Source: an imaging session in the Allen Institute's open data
# When the pictures stop: upper and deep VIP interneurons on a mouse's first day with new images

A mouse had watched flashing photographs for an hour and was sitting still, its pupil small. Then the screen went blank. For about eight seconds little happened. Then VIP interneurons switched on across two visual areas, more than tripled their mean activity, and stayed on, slowly fading, for five minutes. As they switched on, the mouse did not run and its pupil did not widen. These cells are best known for following running and arousal, and most of them had been excited by the very pictures whose removal now set them going.

That was one surprise of this session. The other was how much depth mattered. VIP cells near the surface flared when a picture was seen for the first time, fell nearly silent when the mouse ran during a film, and fired in bursts when it seemed drowsiest. VIP cells a little deeper followed arousal closely and included nearly all the cells that ramped up when a flash was left out.

## The cells and the experiment

VIP cells are inhibitory neurons named for the vasoactive intestinal peptide they make. Other work has shown that they mainly inhibit somatostatin interneurons, which inhibit pyramidal cells and also inhibit the VIP cells in return. Active VIP cells can therefore lift a brake from the local circuit. They receive input from neuromodulatory systems and from higher cortical areas as well as from their neighbours.

Here 84 VIP cells were imaged together with the calcium indicator GCaMP6f in a four-month-old male mouse: 31 in primary visual cortex (V1) and 53 in the neighbouring lateromedial area (LM). The 43 "upper" cells lay 75 or 150 µm down, around layer 1 and the top of layer 2/3. The 41 "deep" cells lay at 225 or 300 µm, so they are deep only by comparison. Seven further apparent cells in deep V1 were optical ghosts of upper cells and are not counted. Activity is given as the percentage rise in fluorescence above resting level (ΔF/F).

A picture flashed for a quarter of a second every three quarters of a second, and the mouse earned water by licking when the picture changed. Occasionally a flash was omitted. The mouse knew the task and had met omissions in three earlier sessions, but it had never seen these eight pictures. Five minutes of grey screen came before and after the task, and a repeated 30-second film ended the session.

The mouse licked for 62 of 95 changes in the first 35 minutes, with many premature licks. It then quit and answered none of the remaining 143, mostly sitting still between a few bouts of running.

## Single flashes excite the cells, yet at rest the stream seems to hold them down

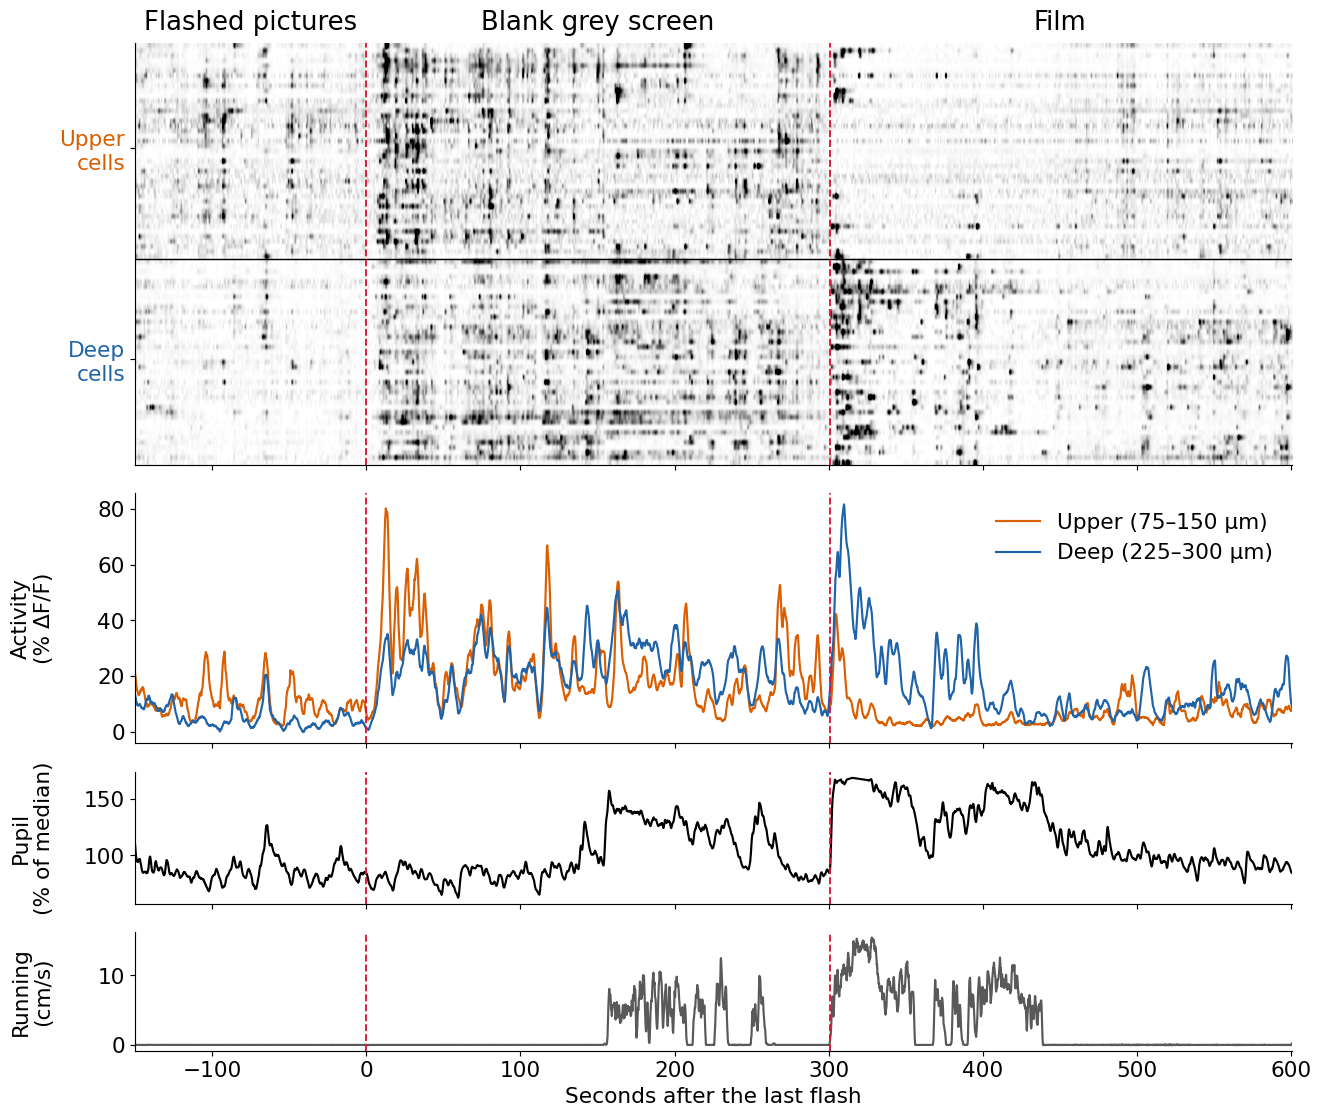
*The last twelve and a half minutes. Each row at the top is one cell, darker when more active. Activity rises after the flashes end, long before the mouse begins to run.*

Over the hour, flashes excited 65 of the 84 cells and suppressed seven. The excited cells reached half their peak about 0.17 s after a picture appeared and peaked at 0.31 s. This agrees with earlier work in which novel pictures drove VIP cells and familiar ones suppressed them (Garrett and colleagues, eLife, 2020).

The end of the flashes revealed a slower effect of opposite sign. Mean activity was 7% over the last two minutes of flashes and 26% over two minutes of the grey that followed. It rose in 76 of 84 cells, at every depth in both areas. The rise became clear 8 s after the last flash and peaked at 13 s.

The usual explanations fail. The wheel stayed still for another two and a half minutes, and the pupil shrank slightly, from 86% to 82% of its median diameter. Gaze and brain position barely moved. The largest comparable step during still periods of the task was about a fifth as big.

Nor was grey alone the cause. With the mouse still and its pupil small, the cells averaged 11% on the grey screen before the task, 8% during the late flashes, and 24% on the grey screen afterwards. They overshot their earlier level by about twofold, but only at rest. During running, the same three periods gave 30%, 28% and 22%.

This looks like a rebound. High-contrast stimuli are known to suppress many VIP cells, probably through somatostatin cells (Millman and colleagues, eLife, 2020). A plausible guess is that each flash brings brief excitation and longer-lasting inhibition, and that over an hour the circuit adjusts to that inhibition. When it drains away, the resting VIP cells are left more active than before. The flashes ended only once, however, and a change of internal state invisible in the pupil cannot be excluded.

## A film silences the upper cells while the mouse runs

When the film began, the mouse broke into a run and its pupil opened wide. That should favour VIP cells. Upper cells in V1 did give a burst lasting several seconds, but then the upper population went almost silent. During running it averaged 4.5% under the film, against 25% under the late flashes and 18% on the grey screen just before. Of the 43 upper cells, 39 were less active under the film than under the flashes. When the mouse stopped, halfway through the film, they recovered to 7%, their level under flashes at a similar pupil size.

Deep V1 cells escaped on average. Those at 225 µm averaged about 48% while the mouse ran during the film and 62% while it ran during flashes. Yet six of the 16 deep V1 cells lost more than half their activity, while seven gained. Deep LM cells lost half to two thirds.

Deep cells also followed the film's content: 37 of 41 repeated their time course across showings more than chance allows, against 18 of 43 upper cells. The repetition was loose, with median correlations between showings of 0.11 and 0.02. The gap narrowed in the five showings the mouse sat through, when 25 upper and 26 deep cells followed the film.

Running therefore does not guarantee VIP activity. A continuous film offers no grey pauses, and in a running mouse it may keep the inhibitory input to upper cells switched on. Why some deep V1 cells resist is unknown, though stronger local excitation would do it.

## Upper cells mark the first encounter with a picture

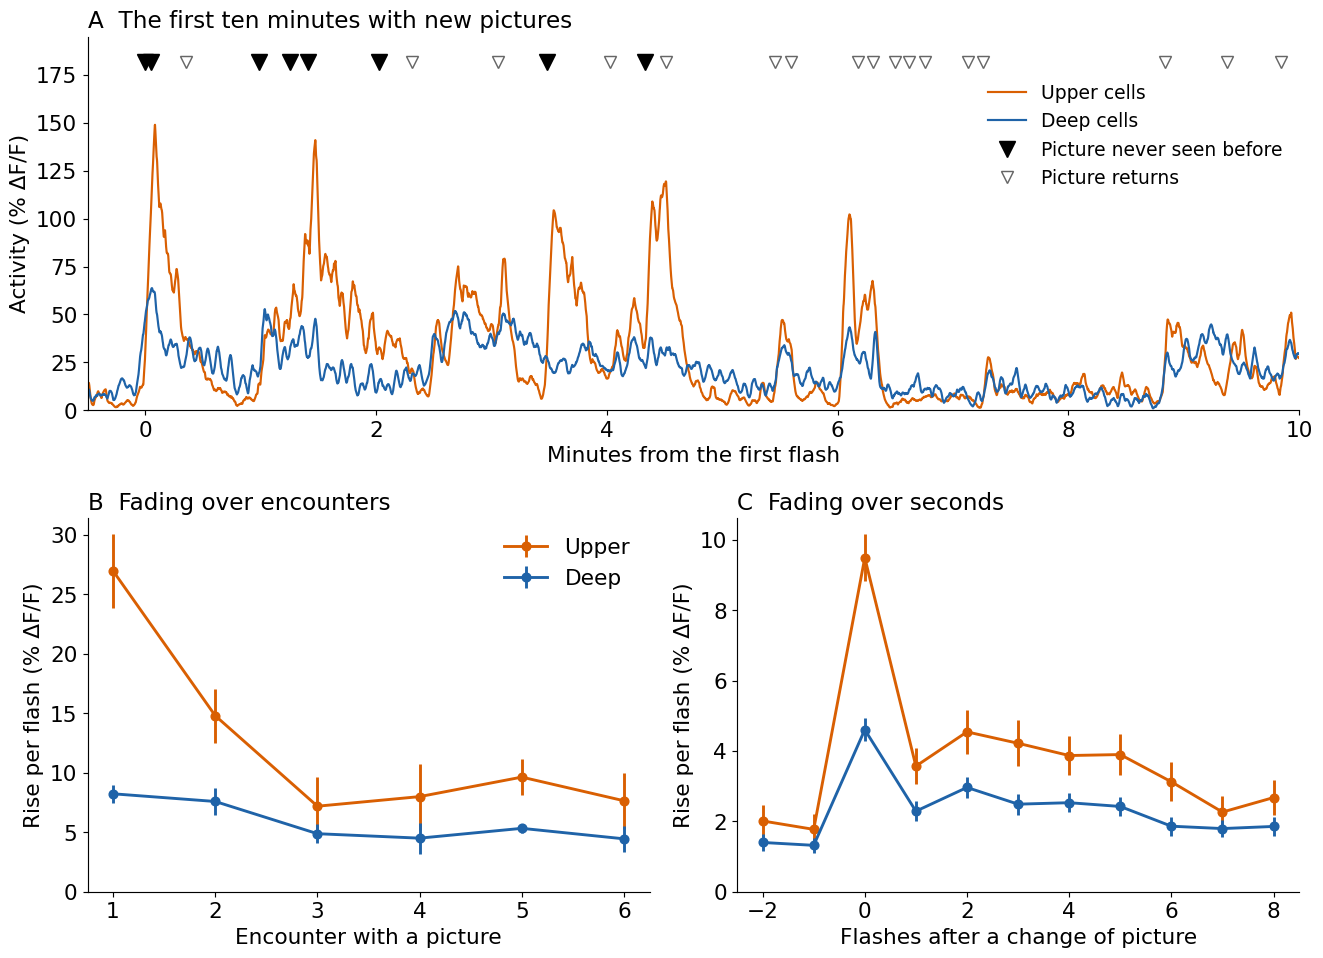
*An encounter is one unbroken run of flashes of the same picture. Panel B uses up to the first eight flashes of each. Error bars are standard errors.*

For the upper cells, much of the novelty wore off within minutes. On the first encounter with a picture they rose by 27% per flash. On the second, typically three minutes later, they rose by 15%, and on the third by 7%, where they levelled off. The drop from first to second encounter held for all eight pictures. Deep cells changed less and later, from 8.2% to 7.6% to 4.9%.

The effect was tied to the picture and not just to the clock. The last two pictures to make their debut, at 3.5 and 4.3 minutes, evoked 30% and 35%, although one at two minutes evoked only 10%. Three pictures returning over the same period evoked 3% to 18%. Water came as often with second encounters as with first. The pupil was somewhat wider on first encounters, but the upper cells' excess remained after allowing for pupil, running and elapsed time (p < 0.001). The deep cells' excess was a fifth as large and less certain. Resting brightness changed by only about 3% across the three encounters, so loss of focus does not explain it.

Strongly responding cells at 75 µm carried most of the signal. By the second encounter the median flash-excited upper cell had lost about a third of its response, and the median deep cell a quarter.

A slower decline followed at both depths. At matched pupil size, deep cells that stayed in focus responded about half as strongly in the last 25 minutes as in the first five (2.9% against 5.4%). The seven upper cells that stayed in focus also halved their response. Measured from minutes 5 to 20, after all the debuts, both groups lost about a third.

Upper VIP cells sit near layer 1, where feedback from other areas arrives. They may receive a signal that a picture matches nothing in memory, and respond by briefly freeing pyramidal dendrites from inhibition. That would be a useful moment to permit learning, but it is a guess. Lasting, picture-specific weakening of their local inputs would look the same.

## A change of picture gets through even after the mouse quits

The cells also adapted over seconds (panel C above). The population rose by 7.1% to a changed picture, against about 1.5% to the flash before it, and 55 cells showed this enhancement individually. The response fell to about 3% on the next flash and to about 2% within six seconds.

This signal did not predict the mouse's choice. While the mouse was working, detected changes evoked 8.5% and missed changes 9.2%, an insignificant difference. After it quit and sat still, repeated flashes evoked almost no rise (0.1%), yet a change still evoked 3.5%. Neither licking nor reward was needed.

The cells also conveyed which picture was showing. Fifty-nine responded differently to different pictures, and 16 of the 37 selective LM cells favoured the same one. The population's response identified the picture in 68% of held-out encounters, where chance is 12.5%. The simplest account is that VIP cells pool input from nearby picture-selective pyramidal cells. Repetition would tire one set of inputs, and a change would recruit a fresh set.

## Some deep cells ramp up when a flash is missing, but not at first

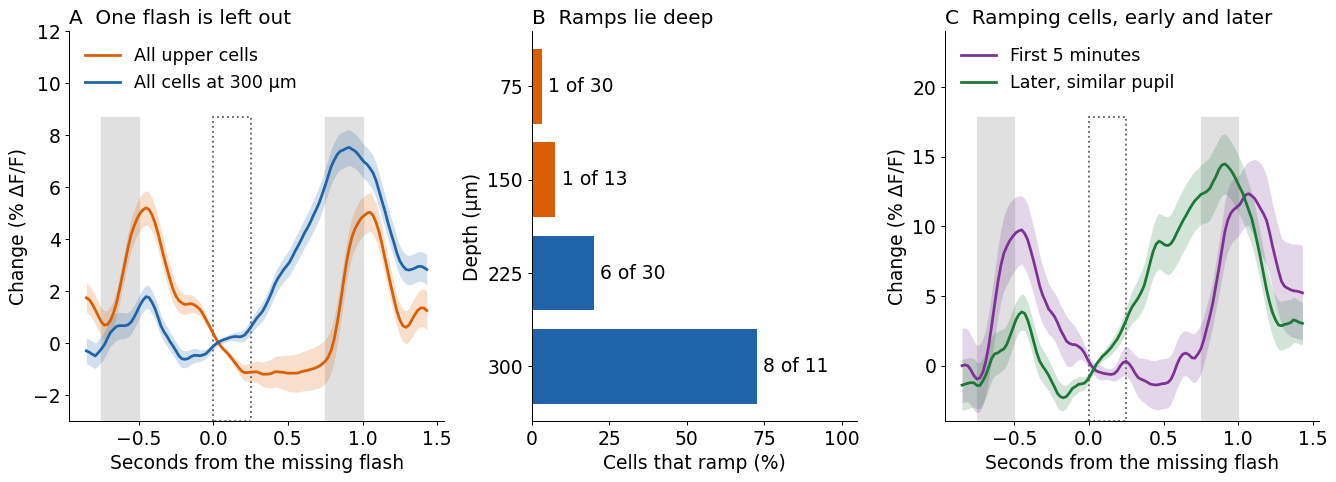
*Grey bars are flashes and the dotted box is the omitted one. Shading around the curves is the standard error across omissions.*

VIP cells are known to ramp up when a familiar picture is omitted, and to do so much less with novel pictures (Garrett and colleagues, 2020). Across the 164 omissions here, 16 cells ramped, climbing by an average of 7% before the next picture arrived.

They were sorted by depth: 1 of 30 cells at 75 µm, 1 of 13 at 150 µm, 6 of 30 at 225 µm and 8 of 11 at 300 µm. The deepest level had the highest share in both V1 (3 of 4) and LM (5 of 7). Cells identified on half of the omissions almost always ramped on the other half, and ramps persisted when the mouse neither ran nor licked.

The ramp was missing while the pictures were newest. Over the 14 omissions of the first five minutes, these cells rose by 0.1%. Over 33 later omissions with a similarly wide pupil, they rose by 10% (p = 0.001), a difference that survived allowing for running. Fading calcium from the larger early flash responses is unlikely to be the whole explanation, because inferred firing during the gap was also about six times higher later. The early sample is small, though, and across all deep cells the difference was only borderline. After those first minutes the ramp grew no further.

A ramp need not be a prediction. Electrical recordings in the same task suggest that such ramps in visual cortex are an after-effect of the preceding picture (Nitzan and Buzsáki, Science Advances, 2025). In the alert mouse here, the climb began before the missing flash was due, which fits either view. More suggestively, the deep cells that ramped most tended to rise most when the flashes ended for good (rank correlation 0.68), and all 16 ramping cells joined in.

Recovery from inhibition could underlie both, with the inhibition building as the pictures become familiar. Against a single process, upper cells rebounded as much as deep cells while hardly ramping, and the ramp takes under a second whereas the final rebound took eight. Arousal may account for part of that delay, since ramps shrank to about 2% when the pupil was small, as it was at the end of the task.

## Deep cells follow arousal, while the upper population is active at both extremes

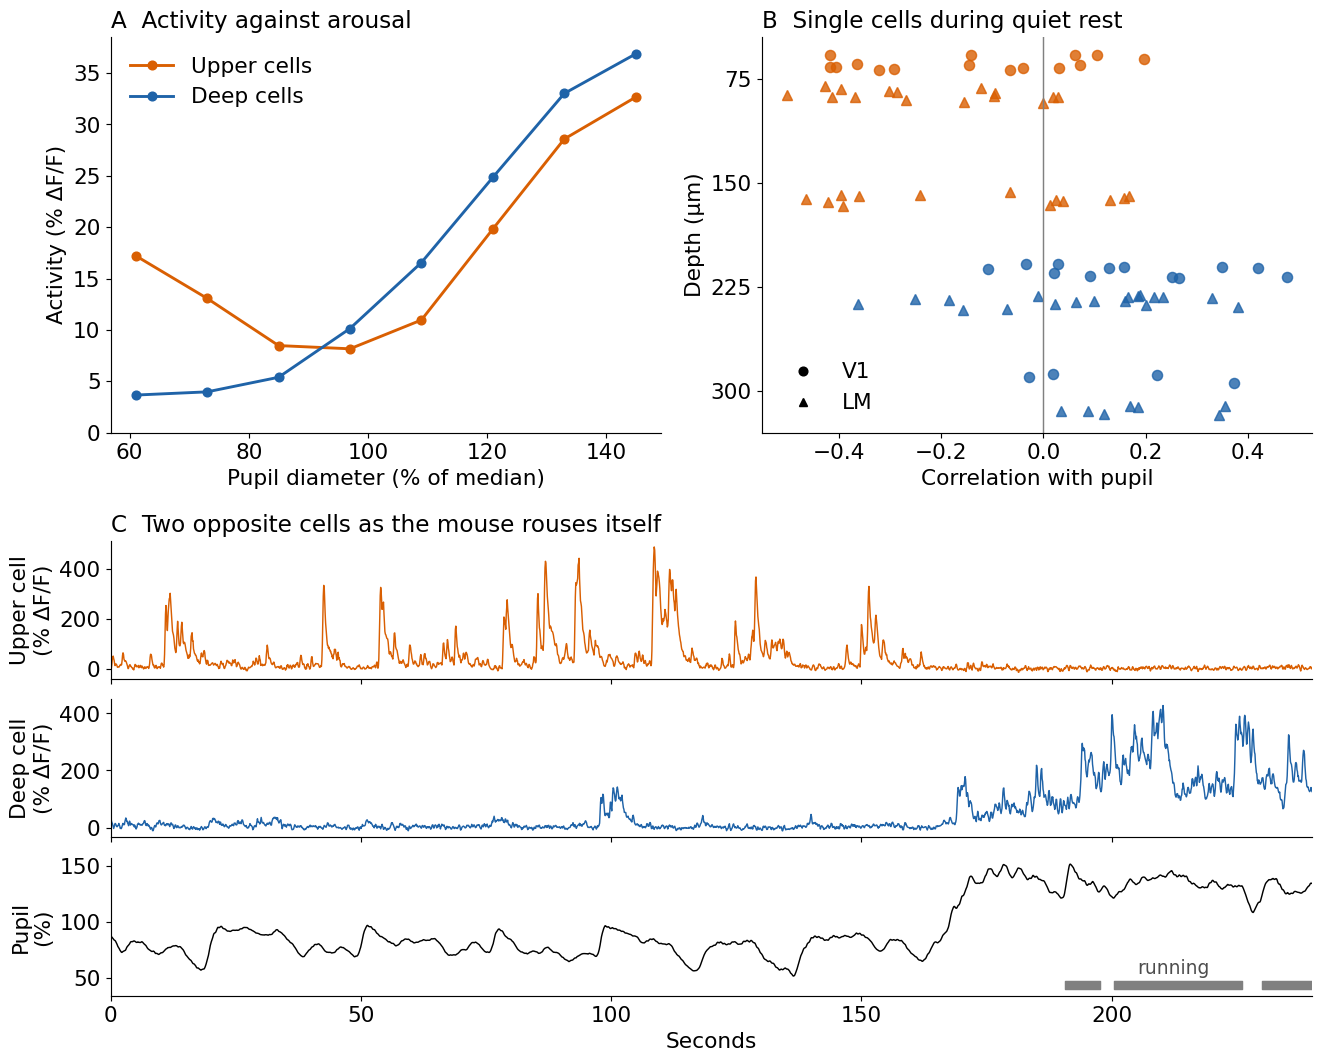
*Panel A covers the task after its first ten minutes. Panel B covers 15 minutes of stillness after the mouse quit. Panel C shows the two unusual cells described in the next section.*

The deep population was close to a gauge of pupil size. Its activity climbed from 4% at the smallest pupils to 37% at the widest, with a correlation of 0.83, against 0.64 for running speed. The correlation was still 0.69 when the mouse was not running. Running added almost nothing once pupil size was known. Visual responses also grew with arousal across the whole population: a repeated flash evoked 4.5% when the pupil was wide and 0.2% when it was small.

The upper population traced a U. It averaged 33% at the widest pupils and 8% in the middle of the range, but rose again to 17% at the smallest. Only 17 of its 43 cells rose at both ends. During quiet rest, 24 upper cells became significantly more active as the pupil narrowed, compared with 4 of 41 deep cells.

This resting activity included shared bursts, about three a minute and each under a second wide. Of 49 bursts, 35 came when the pupil was in the lowest third of its resting range. Upper cells in V1 and LM rose and fell together (correlation 0.61), while deep cells barely joined in. The bursts were not accompanied by extra brain movement, and the link to the pupil survived full removal of the surrounding tissue's glow.

The flashes set the bursts' timing. Most began in the grey just before a flash, and three quarters peaked within 0.3 s after its onset, where chance would put 40%. On the blank screen before and after the task, bursts still occurred but did not favour a narrow pupil.

Other work offers a candidate identity. In mouse V1, most VIP types are more active during running, but a reelin-expressing type, thought to lie in layer 1, prefers the synchronised resting state (Bugeon and colleagues, Nature, 2022). The upper cells here may include that type, swept up in waves of cortical activity that follow the flashes in a drowsy mouse. The deep cells behave as expected of cells driven by acetylcholine or noradrenaline. Neither molecular type nor brain waves were recorded.

## Unresponsive cells, and two opposites

About seven cells showed no reliable response to flashes, changes, omissions or the film. All were upper cells, and some were faint enough for a weak response to be missed.

A bright cell at 75 µm in LM ran directly against the VIP stereotype. After the task's first ten minutes, it produced 48 large calcium transients in 15 minutes of quiet rest and just one in 15 minutes of running. Yet new pictures seemed to reach it. It averaged over 250% for six seconds during the first encounters with three of the eight pictures, two of them while the mouse was running, and reached that level only twice more all session.

Its opposite lay at 225 µm in V1. This cell produced 180 large transients during the same running periods and one during the same rest. It dropped by 16% when a flash was omitted and took no part in the rebound. It needed arousal far more than pictures: while the mouse ran, it averaged about 200% under the late flashes, under the film and on the blank screen before the task.

## What this suggests about the circuit

These results come from one mouse, with one field of view per depth and area and none at 150 µm in V1. About half of the upper cells dimmed markedly over the hour, probably as the focus drifted, so their slow changes are less certain than their fast ones. The two groups also overlap, and depth is at best a stand-in for cell type.

Within those limits, the VIP population did not send one message. If these cells disinhibit their targets as they do elsewhere, deep cells would set a running level of cortical gain that follows alertness, and some would raise it when a picture fails to arrive. Upper cells would add brief episodes of disinhibition, largest on first sight of something new. In the resting mouse, both may work against a slow suppression from ongoing vision, which became visible only when the screen went blank.

